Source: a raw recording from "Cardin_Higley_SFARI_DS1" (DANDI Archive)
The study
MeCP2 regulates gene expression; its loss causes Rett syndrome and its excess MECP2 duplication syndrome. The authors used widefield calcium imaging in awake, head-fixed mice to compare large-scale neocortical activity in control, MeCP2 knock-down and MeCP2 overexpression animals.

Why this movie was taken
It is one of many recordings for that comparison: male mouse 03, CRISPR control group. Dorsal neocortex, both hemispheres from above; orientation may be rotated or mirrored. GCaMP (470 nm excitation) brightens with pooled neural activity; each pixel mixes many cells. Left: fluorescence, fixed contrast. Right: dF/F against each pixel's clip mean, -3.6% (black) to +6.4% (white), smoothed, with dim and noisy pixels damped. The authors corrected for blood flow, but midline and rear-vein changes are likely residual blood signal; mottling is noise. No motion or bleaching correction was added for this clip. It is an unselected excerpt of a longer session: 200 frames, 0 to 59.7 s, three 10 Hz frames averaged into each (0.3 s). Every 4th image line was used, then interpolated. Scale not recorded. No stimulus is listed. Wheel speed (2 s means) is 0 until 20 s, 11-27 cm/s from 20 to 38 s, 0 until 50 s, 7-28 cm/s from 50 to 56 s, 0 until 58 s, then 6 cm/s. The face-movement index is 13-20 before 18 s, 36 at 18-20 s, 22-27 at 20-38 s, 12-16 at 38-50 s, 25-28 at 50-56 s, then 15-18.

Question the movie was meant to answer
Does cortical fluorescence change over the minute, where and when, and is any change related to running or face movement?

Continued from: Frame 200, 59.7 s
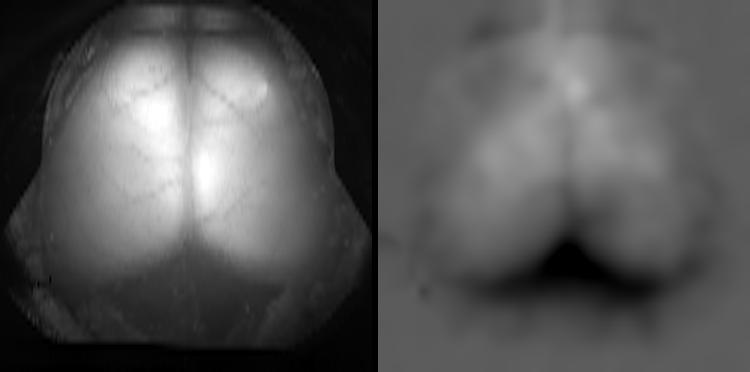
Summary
Cortical neurons fire as thalamic input, recurrent and callosal connections and neuromodulators sum; calcium enters and GCaMP reports the pooled result. In this control mouse, resting cortex already fluctuated: shared bilateral rises and falls of a few percent, frontal cortex included, came within about a second (0.6, 2.4, 4.2, 10.2 s). From about 7 to 18 s most cortex was low between brief rises, with putative limb sensorimotor areas usually among the lowest and retrosplenial cortex fluctuating. At 18.3-19.2 s, as face movement peaked but before measured running, nearly all dorsal cortex rose; limb areas passed 6% at 18.9 s, and frontal-lateral areas peaked next and outlasted them. During running, limb and, from about 30 s, frontal areas held about 1-2% above average. After the stop limb areas fell to 1.5-2.5% below (39-48 s). The second run brought another broad surge (50.4-50.7 s), rear cortex rising first; limb activity ended as the wheel slowed (54.3-54.9 s), a deep low followed at 57.0 s, then a smaller rise at 59.4 s. Arousal signals probably drive the broad surges, and limb commands with stepping feedback the central activity.

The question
Partly answered. Fluorescence clearly changes over the minute, in both hemispheres. It rises broadly around both run onsets (18.3-20.4 and 50.4-50.7 s), stays raised mainly in putative limb sensorimotor and medial frontal areas during running (22.5-37.5 and 51.6-54.0 s), and falls in limb areas at rest (12.3, 39.6-48.6, 57.0 s). The first rise starts with face movement while the wheel is still, so running alone does not explain it. Resting swings (0.6-10.5 s) show that much variation needs no running. Two full runs, 2 s behavior bins, overlapping face and wheel changes, and probable blood signal at the midline and rear veins (22.2, 59.7 s) prevent separating causes or fixing their order; cortical landmarks shift too little for sideways tissue movement to matter. No MeCP2 comparison is possible.

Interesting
1. Frontal-lateral cortex falls from about 5% to 1.3-1.8% below average after the first run onset (21.9-22.2 s) while limb areas stay raised; the second run shows no such dip. The low barely passes the pre-run resting level, so it may be the end of a frontal event rather than suppression, or activity-triggered vessel dilation. Comparing many onsets with 405 nm or reflectance signals, and recording frontal units, would separate these.

2. Retrosplenial cortex forms a compact active patch at rest while limb areas stay low (6.3, 13.2 s), brighter than the vein behind it. In other work retrosplenial cortex is the area most strongly modulated around hippocampal ripples (PMC7096182), but awake ripples can reduce its voltage signal (PMC9876570), so a link is a guess. Its dims during running follow the rear vein closely and are probably largely vascular. Simultaneous hippocampal recording and two-photon imaging of retrosplenial cells would test it.

3. Rear cortex rises before limb and frontal areas at the second onset, by about 0.3-0.4 s (49.5-50.1 s), and again at 59.1 s; at the first onset the difference is below one 0.3 s step. Arousal or visual input could recruit the rear early. The frontal-lateral phase follows the limb peak and appears only in the first run, so different face actions may add it. Confidence is low with so few onsets. Aligning many onsets to face, paw and pupil video at full frame rate would test the order.

